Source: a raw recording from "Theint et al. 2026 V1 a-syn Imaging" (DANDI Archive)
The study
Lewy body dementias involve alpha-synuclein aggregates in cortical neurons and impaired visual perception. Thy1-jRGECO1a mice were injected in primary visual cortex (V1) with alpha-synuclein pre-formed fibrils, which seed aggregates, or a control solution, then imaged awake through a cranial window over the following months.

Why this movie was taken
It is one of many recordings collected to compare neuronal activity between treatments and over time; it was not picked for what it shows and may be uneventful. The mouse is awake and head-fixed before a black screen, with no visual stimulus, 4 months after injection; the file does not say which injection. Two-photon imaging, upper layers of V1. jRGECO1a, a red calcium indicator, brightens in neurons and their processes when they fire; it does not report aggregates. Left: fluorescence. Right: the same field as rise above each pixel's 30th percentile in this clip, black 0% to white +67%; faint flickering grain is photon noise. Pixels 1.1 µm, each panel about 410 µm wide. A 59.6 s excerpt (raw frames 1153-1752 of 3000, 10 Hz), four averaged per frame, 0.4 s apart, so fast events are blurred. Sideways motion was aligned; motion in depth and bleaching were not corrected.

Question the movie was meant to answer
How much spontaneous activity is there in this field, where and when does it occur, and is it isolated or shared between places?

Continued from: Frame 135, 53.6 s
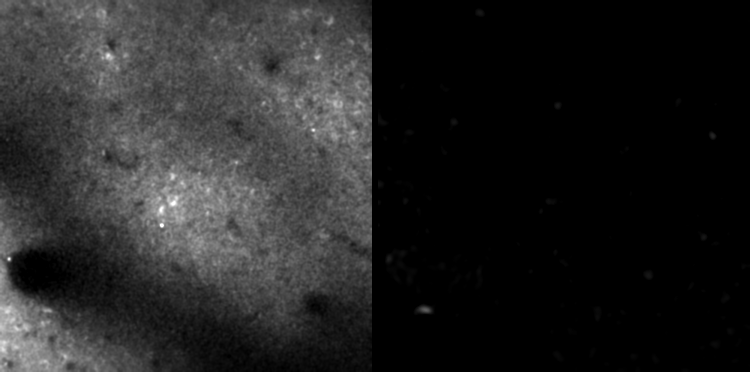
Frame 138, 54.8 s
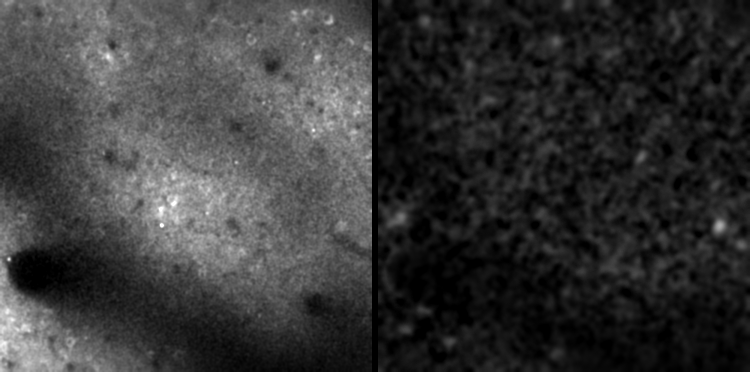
V1 neuropil stays silent for about a second, then recovers within one frame to weak, broad activity with a few weakly active cells. From 53.6 to 54.4 s almost every part of the field is below baseline, deepest at 54.0 s at about 13%, and by 54.8 s it is 7% above. Inert puncta keep their contrast throughout, so dimming of the light or a large loss of focus cannot explain the trough. A field-wide pause in the activity of dendrites and axons, followed by the return of shared input, is the likelier cause. The bright bar beyond the large vessel persists through the trough and is gone at 54.8 s, so a small displacement, perhaps from the mouse shifting, may go with the change of state.

A cell toward the upper vessel-side corner rises at 54.4 s while its surroundings are still low, then fades, which fits a few spikes. At 54.8 s different cells are moderately raised: one near the far edge, one beside the vessel shadow and weaker ones beyond the vessel. Far-upper-corner neurons show clear rings with little rise, so a crisp outline alone does not mean firing. No strong ensemble accompanies the recovery.

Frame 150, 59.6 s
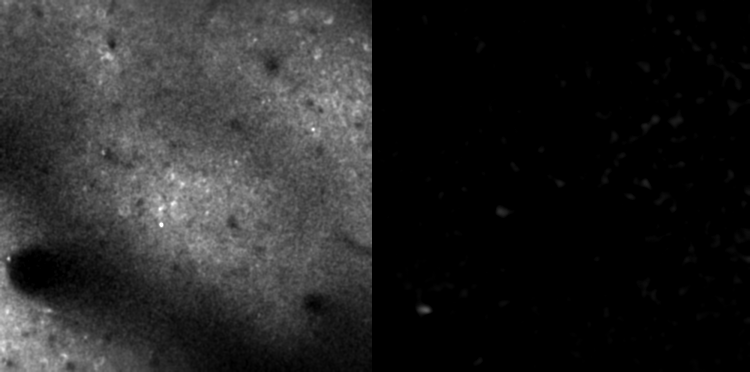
V1 goes through one more shared episode before its activity falls away again. Single far-upper-corner neurons fire at 55.2 and 56.0 s as the neuropil fades, and it is near baseline by 56.4 s. At 57.2 s the neuropil rises broadly, mainly away from the vessel shadow, with modest responses near the centre and beyond the vessel. At 57.6 s a ring-shaped far-upper-corner neuron and a cell about 40 µm from the central pyramidal neuron fire strongly together, with several others across the field, which fits common drive. By 58.0 s only the far-corner neuron is still strong. At 58.8 s these have mostly faded, while another neuron near the upper vessel-side edge fires almost alone.

By 59.6 s somata are silent and the neuropil is about 6% below baseline. Inert puncta keep their contrast, so this is probably another lull, with the far-corner rings dim because those cells are inactive. The bright bar at the vessel margin stands out again as in earlier troughs, so it probably reports slight movement rather than spikes. Across the clip, firing is sparse, often shared over distance with changing partners and sometimes isolated, and it is rarest when the neuropil is lowest; a clear change of focus is limited to 50.8 to 52.0 s.

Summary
Upper-layer V1 neurons receive recurrent, thalamic and arousal-related input. Their spikes admit calcium, which jRGECO1a reports in somata and neuropil; in other Thy1-jRGECO1a mice the signal halves within about 110-180 ms of the last response (PMC6181368). Near-silence at 0.0 s gave way to sparse bursts and brief shared episodes. A central pyramidal neuron joined strongly at 3.6, 12.4, 34.4 and 40.8 s, and also at 17.2 and 52.8-53.2 s. Its partners changed, and it sometimes outlasted them, as at 13.2-13.6 and 34.8-35.2 s, probably by continued spiking. Other episodes had different leaders: two distant cells at 30.8 s, a neuron nearer the vessel shadow at 42.0 s, and cells more than 400 µm apart at 44.8 s. Neuropil sometimes rose with little somatic output (20.8-22.0 s), while some cells fired nearly alone (6.0, 11.6, 19.6 s). Fluorescence repeatedly fell 6-13% below baseline across the field (7.6-8.0, 8.8, 10.0, 28.4-28.8, 39.6-40.0, 53.6-54.4, 59.6 s) and recovered as abruptly. Inert puncta kept their contrast, so these are probably real lulls in neuropil activity, perhaps accompanied by slight movement. Only at 50.8-52.0 s did focus clearly change.

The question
The movie answers partly. Strong activity is sparse: typically about two cells stand out at once, none in a fifth of frames, and about a dozen in the widest episodes (3.6 and 34.4 s). It occurs throughout the field, most repeatedly in the central neuron and a few far-upper-corner neurons, and comes in irregular episodes lasting about one to three seconds. Much of it is shared across hundreds of micrometres with changing partners (12.4, 34.4, 44.8, 57.6 s), but some is nearly isolated (6.0, 11.6, 19.6 s). More cells are active when the neuropil is high (about four per frame) than in the deepest troughs (fewer than one). Rates, exact synchrony and weak participants remain unclear because of averaging, scale clipping, vessel shadows and undetected small depth shifts. The clip cannot identify treatment effects.

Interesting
1. The central pyramidal neuron repeatedly joined shared episodes, yet barely took part at 42.0 s and had dropped out by 44.8 s. It may be strongly coupled to population drive. I am moderately confident of the pattern, less of its cause. Motion-corrected correlations over the full recording, with pupil and running signals, would test it.

2. The neuropil switched on and off across the whole field within 0.4 s, by up to about 16% of baseline, for example off at 7.6 s and on at 40.4 s. Somata usually followed, but not always: neuropil rose with few active cells at 20.8-22.0 s, and one cell fired as neuropil fell at 11.6 s. Shared axonal input, often too weak to make these cells spike, could explain both. I am fairly confident that the troughs are not loss of focus, less so that they are purely neural, because blood volume was not measured and a bright bar at the vessel margin appears with them. Imaging with an activity-independent second fluorophore, plus running and pupil signals, would test it.

3. Bright puncta near the central neuron stayed visible from 0.0 to 59.6 s, whether it was active or silent. They could be lysosomal indicator, as reported for jRGECO1a (PMC4846379, PMC6181368), or autofluorescent lipofuscin. I am confident that they persist, but not of their identity. Spectral imaging and LAMP1 staining of the same cell would distinguish these.

